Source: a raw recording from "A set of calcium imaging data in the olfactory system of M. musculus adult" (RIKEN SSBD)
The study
In vivo two-photon GCaMP imaging of the adult mouse olfactory system (sensory neuron cell bodies, their axon terminals in glomeruli, mitral/tufted cells), comparing activity during nasal airflow (natural breathing, artificial sniffing or continuous flow) and during odors at several dilutions.

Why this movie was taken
It is one trial of many, here butyric acid 1:100 (inferred from the label) for 12 s in a tracheotomized mouse with artificial sniffing, about one cycle per 0.6 s (inferred). GCaMP3 reports calcium in mitral/tufted cells, probably dendrites in glomeruli (inferred). Both panels show the same 433 x 24 µm strip. Top: gray fluorescence, fixed contrast. Bottom: dF/F against the 48-53 s mean, blurred 4 µm; black no change, red +30%, yellow +80%, white +150% or more, blue -25%, cyan -50%. The 276 frames, each a mean of 3 scans, are 0.101 s apart and cover 48.0-75.9 s of an 81 s recording. Stimulus times were not recorded; onset near 55 s is inferred from other sampled trials. No breathing trace; no motion or bleaching correction. The trial was not chosen for its content and may be uneventful.

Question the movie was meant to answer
Does calcium in the strip change around the odor exposure, and if so where, when, in which direction, and with any relation to the sniff cycle?

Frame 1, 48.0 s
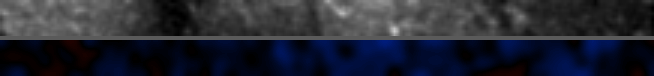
The strip probably crosses several glomeruli of the olfactory bulb, where mitral and tufted cells spread their apical dendritic tufts to receive glutamate from sensory axons. In the bulb generally, each glomerulus collects axons of neurons expressing one odorant receptor, and juxtaglomerular interneurons shape, and often suppress, what the tufts pass on. Sensory neurons also respond to airflow itself, so inhalation can drive the mitral/tufted cells rhythmically without any added odor. With the trachea bypassed, a pump sets that rhythm here, about one sniff per 0.6 s, and the trial asks how butyric acid changes the activity riding on it. GCaMP3 reports the calcium that enters as these cells depolarize and fire, but its slow decay blurs successive sniffs together.

The cells are now at rest, about 7 s before the inferred odor onset. Resting GCaMP3 fills broad, mottled neuropil, interrupted by a dim gap that could be a vessel or the border between glomeruli; a few small bright spots may be dendrites or somata. Calcium sits slightly below its baseline mean through the middle of the strip and toward one end, with only faint patches above it. This could be a trough between sniffs, but one frame cannot separate that from noise or slight tissue movement.

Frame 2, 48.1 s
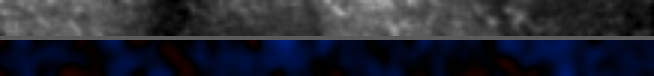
The mitral/tufted cells remain near rest, with no calcium event across this tenth of a second. Calcium still sits below its baseline mean over most of the strip: the bright neuropil in the middle recovers from about 5% to 2% below, while the dimmer neuropil beside it, the tissue beyond the dim gap and the dim end stay or slip 2-5% below. If the strip was in a trough between sniffs, recovery starting in the middle could be the start of the next inhalation's drive, since 0.1 s is about a sixth of a cycle. Yet the shift is about as large as the scatter between neighbouring patches, so one pair of frames cannot settle it.

The compact bright spot, perhaps a dendrite or soma, also looks dimmer and less sharp. Its neighbourhood is no dimmer overall, so this need not be a fall in calcium. Only a change recurring about every six frames would point to sniff-locked activity.

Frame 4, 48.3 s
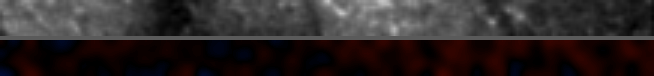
Calcium in the mitral/tufted cells may be rising weakly with a sniff, as most of the strip moves from slightly below its baseline mean to slightly above it within 0.2 s. The bright neuropil past the middle rises first, along with the small spots near its far edge, while the dimmer neuropil across a sharp border stays low and reaches baseline only a tenth of a second later. If that border separates two glomeruli, sensory axons of different receptor types may be driving their tufts at different phases of the inhalation.

Two things argue for caution. The strongest patches fade within one frame, faster than GCaMP3 normally releases calcium, and the dim gap brightens slightly too. Tissue moving with the heartbeat or pump could therefore mimic this change. Odor is not expected for several seconds.

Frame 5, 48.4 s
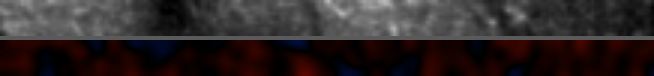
The mitral/tufted cells probably hold the weak elevation reached at 48.3 s, as much of the neuropil stays 1-3% above its baseline mean. The dimmer neuropil between the gap and the sharp border now joins in, climbing to about 3% above, just as the bright neuropil across the border begins to slip from about 3% to under 2%. Persistence over two frames suits GCaMP3's slow decay better than the single-frame flashes did, so a weak sniff-driven depolarization remains possible, with the dimmer neuropil following roughly a tenth of a second behind.

A patch on the dim side of the border is brighter still, while small patches just across it lie below baseline. Separate glomeruli following the sniff at different phases could produce such opposite changes. The border itself does not move sideways measurably, so sliding tissue is an unlikely cause, but patches this small are within noise and only the averages over each side carry weight.

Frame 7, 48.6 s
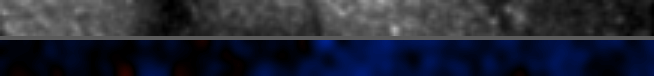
Calcium in the mitral/tufted cells probably falls as sniff-driven input wanes, and the weak elevation of 48.3-48.4 s ends within 0.2 s. The bright neuropil beyond the sharp border drops below its baseline mean first, while tissue on the gap side still holds patches above it. A tenth of a second later the fall deepens there, to about 6% below, and reaches the gap side more weakly. The bright neuropil also led the rise, so its glomerulus may receive its drive earlier in the inhalation, though one cycle cannot establish that.

This low comes about 0.5-0.6 s after the dip at 48.0-48.1 s, close to one sniff cycle, and its breadth makes it more convincing than the earlier flickering patches. The bright spot stays in place, so sideways sliding explains little, but a small shift in depth could dim broad neuropil. The speed is within GCaMP3's reach, since it releases calcium at about 5 per second at 37 °C, a half-time near 0.13 s [PMC4630588]. Further repeats are needed.

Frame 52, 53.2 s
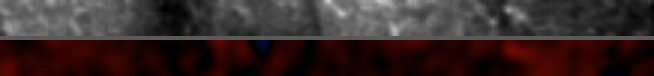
Mitral/tufted calcium still follows a steady rhythm of about 0.6 s, the inferred artificial sniff, with no sign yet of an odor response. Across this interval the bright neuropil beyond the sharp border swings about 4-5% either side of its baseline mean in every cycle, too regular for random noise. In the latest cycle broad neuropil is raised at 52.6 s, falls through 52.8-52.9 s and is raised again by 53.2 s. The dimmer neuropil on the border's gap side repeatedly lags the bright neuropil by about 0.1 s, which supports the idea that two glomeruli receive airflow-driven input at different phases.

The dim tissue at the far end, beyond the small bright spots, pulses with the middle but less steadily. Its peak near 52.5 s reaches about 10% above baseline, against 3-5% early in the recording, yet its trough still falls to baseline or just below, so any slow gain of calcium is slight. The thin bright processes also sharpen at the peaks and blur in the troughs, so pump-driven focus shifts could produce part of the rhythm.

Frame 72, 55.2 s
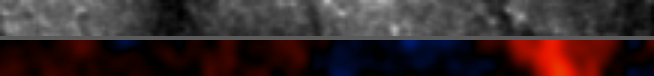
The mitral/tufted cells in the dim tissue beyond the small bright spots probably begin their odor response here, close to the inferred onset. Calcium there stays about 3% below its baseline mean until 55.1 s, then jumps to about 20% above it, and to 30-35% in its brightest streak, within a tenth of a second. Such speed suggests many tufts depolarizing almost together under a burst of sensory glutamate. The rise ends abruptly before the far edge, as expected of a single glomerulus, and the bright spots stay in place, so a tissue shift is unlikely.

The bright neuropil past the sharp border only repeats its weak rhythm, rising at 54.8-55.0 s and waning by 55.1 s. That fall begins before the jump, so it needs no lateral inhibition. The new response follows its rise by 0.3-0.4 s, perhaps a later sniff phase or simply odor arrival. The slight gain seen in this dim tissue near 52.5 s did not last.

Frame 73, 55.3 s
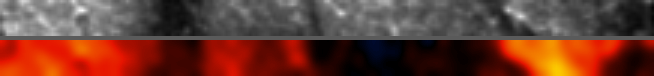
A second group of mitral/tufted cells now responds, so the odor probably activates several glomeruli with different delays. In the neuropil on the far side of the dim gap, calcium climbs from near baseline to roughly 30-45% above it in 0.1 s, one frame after the first responder, which itself grows to about 50-60%. The tissue between the gap and the sharp border rises more weakly. Receptor affinity and local inhibition commonly set such latencies in the bulb, so the later tufts may receive weaker or slower sensory drive within the same inhalation.

The bright neuropil past the border stays at or slightly below baseline although responders flank it. Its sensory neurons may bind butyric acid poorly, or interneurons may hold its tufts down; a trough of its own rhythm would look the same. Fine processes also sharpen, so focus shift may add a little, but it would hardly produce rises this large while sparing the middle.

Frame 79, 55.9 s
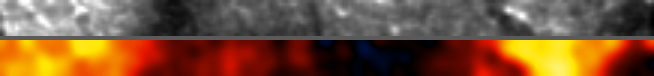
The odor now drives two glomerular groups in different temporal patterns. In the mitral/tufted tufts beyond the dim gap, calcium averages about 65% above baseline at 55.4-55.5 s, drops to roughly 32% by 55.8 s, then jumps back to about 62% within one frame. The half-second repeat matches the sniff, so each inhalation probably brings a fresh burst of sensory glutamate. The first responder instead climbs to about 76%, near 90% in its core, and sags only to about 63% before rising again. Its sensory input may outlast the inhalation, or GCaMP3 may sum closely spaced bursts.

The bright middle neuropil rises about 8% above baseline at 55.4-55.5 s, so its low at 55.3 s was probably a trough of its own rhythm. It then falls to 2-3% below baseline by 55.8 s, about 5% below at its centre, and recovers. That is no deeper than its troughs before odor, so lateral inhibition is not needed. Processes sharpen at the peaks, so focus shift may exaggerate the pulsing, yet it cannot easily explain such unequal swings between glomeruli.

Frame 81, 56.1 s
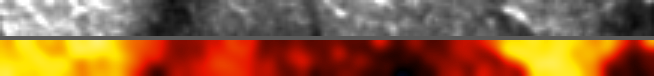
The second odor-driven burst probably reaches its peak in the mitral/tufted tufts beyond the dim gap. Calcium there climbs from about 62% to 81% above baseline by 56.0 s, then slips to 76% by 56.1 s. This clearly exceeds the first peak of about 66%, so GCaMP3 may be summing successive inhalations or the odor drive may still be building. The first responder hardly changes, at about 75-77% with a core near 85-90%, which fits longer-lasting input or calcium that clears slowly between sniffs.

The middle now joins in. Tissue between the gap and the sharp border rises to about 25%, more in patches, and most of the bright neuropil goes from near baseline to about 13% above it, leaving one pocket near baseline. This argues against strong sustained lateral inhibition, since the middle rises while its neighbours stay high. It could reflect weak odor drive, the middle's own sniff rhythm, or fluorescence scattered from the responders; the dim gap's elevation, near 20%, makes some scatter plausible.

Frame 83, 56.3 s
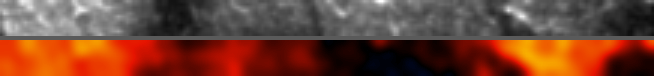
The second odor-driven burst is ending in both responding groups, probably as this sniff's glutamate release wanes and the tufts clear calcium. The mitral/tufted tufts beyond the dim gap fall from about 76% above baseline to 61% and then 45% within 0.2 s. The first responder falls over the same frames, from about 75% to 65% and then 49%, only a little less steeply. That is a deeper sag than after its first burst, so its input follows the sniff more than it seemed to at 55.9 s. A fall of about 40% in 0.2 s is compatible with GCaMP3, which releases calcium with a half-time near 0.13 s at 37 °C [PMC4630588], so it needs no focus shift.

The bright middle neuropil drops from about 13% to 3% above baseline, with its centre at baseline, while its neighbours stay high. Scattered light would still be adding signal, so scatter explains little of its pulse; its own sniff rhythm fits better, with some inhibition possible. The tissue between gap and border keeps about 15-20%, perhaps a weak odor response.

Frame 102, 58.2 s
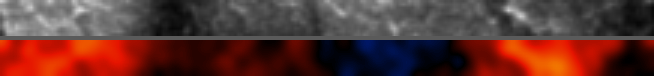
The odor response has settled into sniff-locked bursts in both responding groups. Over the latest 0.6 s cycle, the mitral/tufted tufts beyond the dim gap swing from about 33% above baseline to 77% and back to 31%, close to but not above their 81% peak at 56.0 s. The first responder now swings from about 55% to 23%, losing most of its plateau. Its sustained input has probably waned through receptor adaptation or growing inhibition, leaving a fresh burst per inhalation. It peaks about 0.1 s earlier and is already rising again while the other group stays low. A shared focus shift cannot easily produce that phase difference.

The bright middle neuropil keeps the rhythm it had before odor, with much the same size and spacing, peaking near 7% above baseline and dipping 2-3% below. Only a pocket at its centre spends most of the cycle slightly below baseline, about 5% in the trough. That is too little to demonstrate lateral inhibition, although weak local inhibition is possible. The tissue between gap and border peaks at about 26%, slightly later than its neighbour, which favours a weak response over scatter alone.

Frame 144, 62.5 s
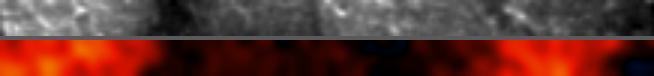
The odor response persists about 7 s after its inferred onset, but it is weakening, most of all in the first responder. Over the latest 0.6 s cycle, its mitral/tufted tufts swing only from about 33% above baseline to 9%, down from 55% and 23% near 58.2 s, then regain about 29% in a single frame. Each inhalation therefore still delivers a sharp burst, while the calcium left between sniffs has mostly cleared. The tufts beyond the dim gap keep more, about 24-63%, and still peak roughly 0.1 s later. Unequal decline probably reflects receptor adaptation or presynaptic inhibition that differs between glomeruli; bleaching should affect both groups more evenly.

The bright middle neuropil moves the other way, its sniff peaks growing from about 7% to 14% above baseline while its troughs rise to baseline and its timing stays the same. This argues against progressive bleaching. Its airflow drive may be strengthening, a weak odor response may be building, or weak inhibition from its waning neighbours may be lifting; a slow focus shift remains possible.

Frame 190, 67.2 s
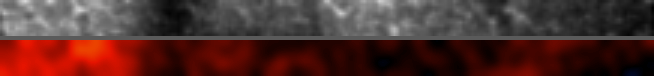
The odor response has settled near a steady state about 12 s after its inferred onset, so the weakening noted at 62.5 s has largely levelled off. In the latest 0.6 s cycle, the first responder's tufts still jump to about 32% above baseline and fall to 7%, while the tufts beyond the dim gap swing between about 26% and 65%. Receptor adaptation and inhibition have probably come close to balancing the drive from each inhalation.

The first responder peaks about 0.1 s before the other group and clears sooner, back to about 20% while its neighbour is still close to its own peak, so its input is probably earlier and briefer. A shared focus shift cannot readily explain that order. The bright middle neuropil pulses too, to about 16% after reaching 20% near 64.5 s, and its troughs now stay near baseline, which further weakens the case for sustained inhibition.

Odor should end about now, but the current low matches the trough one cycle earlier, so it does not show offset. A missing next burst would.

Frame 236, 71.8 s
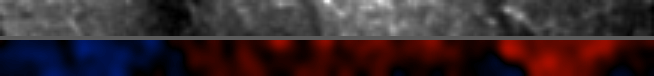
The odor drive has stopped. Both responding groups miss the sniff burst due at about 67.4-67.5 s, 12 s after onset. The tufts beyond the dim gap decay smoothly from 65% above baseline at 66.9 s to zero by 67.7 s, then stay about 5-8% below it with no detectable sniff rhythm until a weak one reappears late in the interval. The first responder also falls 5-9% below baseline at 67.8-68.6 s, its airflow pulses nearly absent. Sensory neurons too adapted to pass on airflow drive, or lingering inhibition, could explain both deficits; in other work, reduced mitral/tufted calcium nearly always accompanied reduced glutamate input [PMC8059884]. The bright middle, which never lost its rhythm, stays slightly above baseline, so general bleaching is unlikely.

The first responder then resumes pulsing, and the pulses grow over about 2 s to 20-23% above baseline, well beyond its weak rhythm before odor. Growth after a silence argues against residual odor. They now peak nearly in step with the middle rather than 0.1 s ahead as during odor, which suggests airflow is the driver. The tissue between gap and border again lags by about 0.1 s. Nearby processes sharpen at the peaks, so focus movement may add to these pulses.

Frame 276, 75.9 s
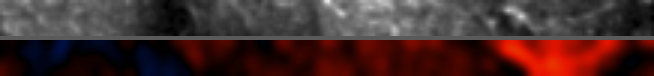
The strip has returned to an airflow-timed rhythm, but the first responder's pulses remain larger than before odor. Over the latest 0.6 s cycle, its mitral/tufted tufts fall from about 23% above baseline to 6%, then reach 25% within 0.2 s, near 30% in their core. This is no smaller than at 71.8 s and still in step with the middle, so residual odor washing out is an unlikely cause. Stronger airflow drive or a lasting rise in tuft excitability could explain it; fine processes again sharpen at the peaks, so focus movement may contribute.

The bright middle neuropil swings from about 12% to slightly below baseline, and the tissue between gap and border again lags by about 0.1 s. Glomerulus-specific airflow timing thus appears to have survived the odor.

The tufts beyond the dim gap have regained a weak sniff rhythm, about 1.6% either side of their mean, close to its size before odor, and their deficit has shrunk from 5-8% to about 0-3%. Recovery of both together favours fading inhibition or adaptation over progressive bleaching, with drift still possible.

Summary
Mitral/tufted tufts receive glutamate from odorant-receptor-specific sensory axons in each glomerulus, and artificial sniffs deliver that drive in pulses. Before odor (48.0-55.1 s), calcium followed a weak, regular 0.6 s rhythm, with the middle neuropil about 0.1 s ahead of tissue nearer the gap. The first responder jumped at 55.2 s, and the tufts beyond the dim gap followed at 55.3 s. Both groups then burst with each sniff. The first responder peaked near 77% above baseline around 56.0 s and sagged to about 33% by 62.5 s, probably through adaptation or inhibition. The tufts beyond the gap held better, peaking at 81% and still reaching 65% at 66.9 s. The bright middle kept its own sniff rhythm throughout, with unchanged timing, and its peaks grew from about 7% to 15-20% late in the odor. Both groups missed the burst due near 67.4-67.5 s and fell 5-9% below baseline. The first responder was almost silent until about 68.6 s, then resumed pulsing and grew to about 25%. The gap-side tufts lost their sniff rhythm for about 4 s and had nearly recovered by 75.9 s.

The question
The movie answers most of it clearly. Calcium rises strongly in two glomerulus-sized regions flanking the middle, from 55.2-55.3 s (both high at 55.9 s), and the bursts stop near 67.4 s. That 12 s span matches the inferred exposure, although no stimulus times were recorded. The response pulses at the inferred sniff period, with group-specific timing (58.2 s), but without a breathing trace the phase of inhalation is unknown. Decreases follow odor in both responding groups, while the middle shows no convincing suppression during it. Three other butyric acid trials of the same strip repeat the onset, the unequal adaptation, the gap-side deficit and the first responder's silence and regrowth, so chance drift is an unlikely cause. They are one field in one animal, and none is an odor-free control. Percentages understate the dim first responder, because detector offset was not subtracted, so sizes should not be compared between regions.

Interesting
1. After odor both groups fall below baseline and lose airflow pulses while the middle keeps its own. This could be sensory adaptation or lingering inhibition. Sure of the dip, unsure of its cause; in other work suppressed mitral/tufted calcium nearly always came with reduced glutamate input [PMC8059884], which favours a sensory origin. Test: image the sensory terminals or glutamate in the same glomeruli; adaptation should depress them too, while inhibition within the bulb might spare them.

2. The first responder pulses more strongly after odor (to about 25%) than before (mostly 3-5%, at most 10%), after a silence of about a second. In all four trials the pulses start small and end large, so the change must reset between trials. Stronger airflow drive or raised tuft excitability could explain it; residual odor is unlikely, because the pulses grow and keep airflow timing. Fairly sure of the change, unsure of its cause. Test: follow recovery for minutes, compare blank-air trials, and correct motion in three dimensions.

3. During odor the first responder's sniff pulse runs about 0.07 s ahead of the gap-side group and 0.1 s ahead of the middle, though without odor it is nearly in step with both, and it loses more of its response. Odor thus shifts its timing within the sniff. Receptor affinity or presynaptic inhibition could set both. Fairly sure of the shift, which repeats in all four trials, unsure of the mechanism. Test: vary concentration and sniff rate, scan faster, and block GABA-B receptors.

